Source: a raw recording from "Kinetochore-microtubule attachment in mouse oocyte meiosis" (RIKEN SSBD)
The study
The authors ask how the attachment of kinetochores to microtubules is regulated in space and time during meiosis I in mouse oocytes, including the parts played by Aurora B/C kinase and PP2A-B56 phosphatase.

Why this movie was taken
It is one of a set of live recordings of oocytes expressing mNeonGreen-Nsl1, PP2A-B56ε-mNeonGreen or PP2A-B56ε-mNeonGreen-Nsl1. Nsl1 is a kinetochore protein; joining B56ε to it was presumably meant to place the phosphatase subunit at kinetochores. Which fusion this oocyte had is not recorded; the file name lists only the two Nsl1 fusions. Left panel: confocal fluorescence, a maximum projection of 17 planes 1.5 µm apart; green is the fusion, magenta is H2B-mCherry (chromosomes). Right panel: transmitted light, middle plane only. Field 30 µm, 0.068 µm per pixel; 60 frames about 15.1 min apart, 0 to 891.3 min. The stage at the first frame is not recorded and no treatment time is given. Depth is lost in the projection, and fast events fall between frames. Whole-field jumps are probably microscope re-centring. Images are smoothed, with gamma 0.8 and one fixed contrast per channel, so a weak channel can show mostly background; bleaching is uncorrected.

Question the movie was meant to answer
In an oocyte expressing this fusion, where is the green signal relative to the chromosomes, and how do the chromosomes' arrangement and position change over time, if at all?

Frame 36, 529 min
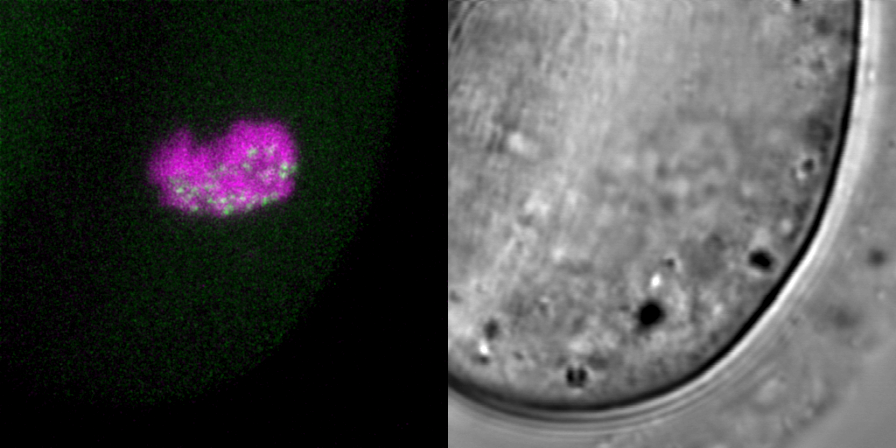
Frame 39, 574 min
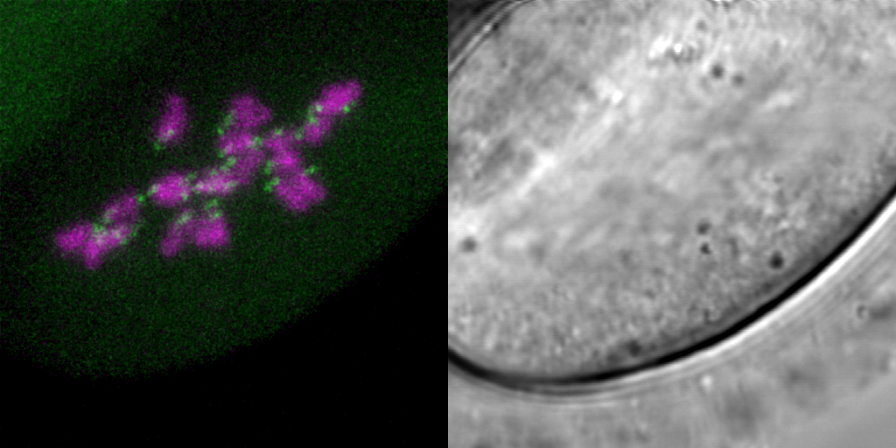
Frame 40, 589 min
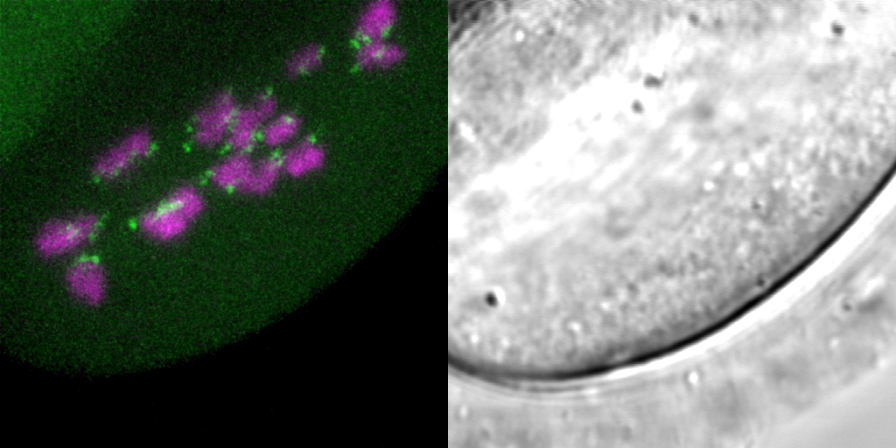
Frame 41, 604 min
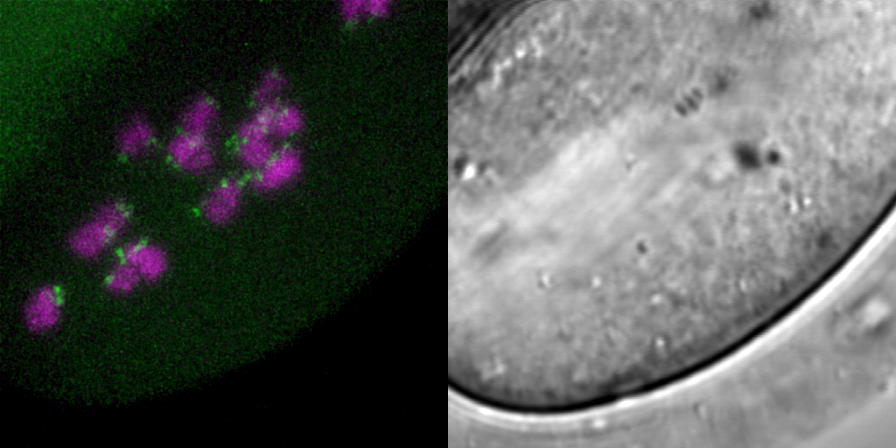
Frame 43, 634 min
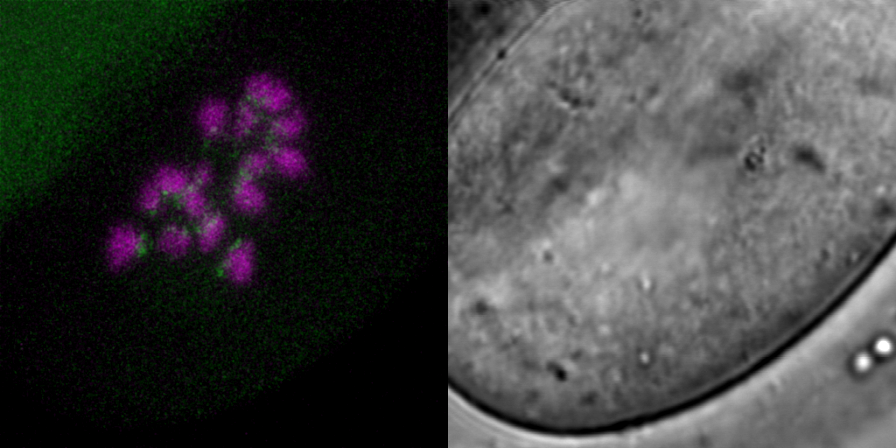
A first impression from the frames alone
The two products of meiosis I diverge in free fusion, while kinetochores in the dark compartment keep theirs. Seen: diffuse fusion is about equal on both sides at 529 min. The neighbour then brightens step by step. The filmed compartment holds until about 604 min, drops sharply by 634 min and is nearly dark at 891 min, yet its kinetochore foci remain. Bleaching and illumination drift should lower both sides together. Inference: cytoplasmic continuity ends at about this time. The oocyte keeps translating the injected mRNA, the polar body leaks or degrades free protein, and kinetochore-bound fusion exchanges slowly. The drop between 604 and 634 min is abrupt enough to suggest an event such as membrane failure or altered degradation, although a focal shift could sharpen it.

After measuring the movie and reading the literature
Polar body loses free kinetochore protein, keeps bound
In two of two mouse egg cells where both halves of the first division were filmed, the small cast-off cell became much dimmer in freely floating kinetochore protein while its neighbour grew brighter, and spots of that protein on the cast-off chromosomes lasted for hours longer.

When a mouse oocyte finishes meiosis I it casts off half its chromosomes in a small first polar body. The reader saw free green fusion fade on the filmed side of the cleft and grow on the other, while kinetochore spots stayed.

The tests that would settle the cause cannot be run here: dye entry, an inert protein, blocked translation or proteolysis, photobleaching recovery, and single planes. One test came out partly against the reading. In a maximum projection with clipped black, fewer planes inside a thin cell lower the displayed level by about 8-14 units even at constant signal, similar to the fall measured. Integrated chromosome signal also fell 22-37% around the drop. The amount lost is therefore unknown.

The divergence itself is there in 2 of 2 oocytes where both products are in view. In this movie the ratio is 0.50-0.56 until 589 min, then 0.39, 0.24, 0.12 and 0.09, and near 0.05-0.13 to the end. A band matched to the outer membrane falls alike, and the neighbour brightens, which excludes bleaching or lamp drift. The fall takes 45-75 min and is not abrupt. Equality at 529 min is unreliable, since only the neighbour's rim is visible.

In L2, from the same day, oocyte chromosomes mark the bright side and the polar body is the dark side. Its free signal falls at about 604-619 min and is near black later with bright spots, although a stack shift affects frames 44-49. A third movie, L6, shows only the retained cell; its free signal rises after anaphase, with chromosomes also brightening.

Spots persist in 2 of 2 oocytes. Here the number above threshold is 44-62 before and 46-67 after, with contrast down about 40% and partly recovering. In L2, 28 spots become 7 in the last interval, as the vacuolated polar body shrivels.

Two separate pools is the best reading, at about 60%. Divergence and persistence are seen; translation, leakage, proteolysis and slow exchange are inferred. Red follows green (r = 0.96), so the change may be general or bleed-through. Both oocytes share session and stage, so timing cannot be assigned.

The nearest opened paper, PMC10654508, reports an egg-side boundary for new protein at the midbody before abscission; PMC3179692 states polar bodies degenerate. What remains is a live time course in two oocytes. The source abstract is silent, and the paper was not found or read. The finding is real but largely expected.

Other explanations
1. Depth, thickness or focus change acting through maximum projection and black clipping. For: noise simulation gives a fall of similar size; H2B sum falls 22-37%; L2 has a stack shift. Against: rim-matched band agrees; L2 fall starts by f41-42 with both chromosome sets visible; L2 polar body stays near black at f52-59 when refocused, with bright foci. About 25% as main cause of the fall; very likely a contributor.
2. Bleaching or lamp drift: should lower both sides; the neighbour rises. Under 5%.
3. General cytoplasmic change, not fusion-specific: red follows green, r = 0.96. About 50%, compatible with the main reading; bleed-through not excluded.
4. Shared disturbance at about 604-634 min: L9 and L2 share date, and anaphase within about 15 min, so clock and stage cannot be separated. About 15% as trigger.
5. Failing polar body: supported in L2 (1 of 1 with visible vacuolation and collapse), not visible in L9. Part of the main reading as cause of loss.

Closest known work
PMC10654508 (opened, parts read), nearest: at early telophase I in mouse oocytes, newly made protein at the midbody sits on the egg side of a cap and is absent on the polar-body side. Same: the egg keeps new protein that the polar body does not get. Differs: fixed label before abscission, no hours-long live free pool, no loss from the polar body. Left as new: the live time course in 2 oocytes and bound spots outlasting free signal.

PMC3179692 (opened by keyword): says polar bodies are destined for degeneration or apoptosis. Same: decay expected. Differs: no protein time course in the passages returned.

Not opened, abstract openings only: PMC7363986, PMC11442388, PMC6680117, kinetochore attachment; nothing on a polar-body free pool there.

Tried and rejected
- Fixed corners as compartments: views move; replaced by cleft-parallel and rim-matched bands.
- Circle fits for identity: failed on most frames, unused.
- L2 strip at f42-46 contaminated by oocyte pixels; profiles used instead, with oocyte haze left at f45-49.
- One-frame loss in L9: rejected.
- Fold-changes, including a thirtyfold rise in L6: withdrawn, because black is clipped.
- Round green-filled body in the L2 polar body, f43-51: nucleus or vesicle, not pursued; absent in L9.
- Search on kinetochore turnover refused.

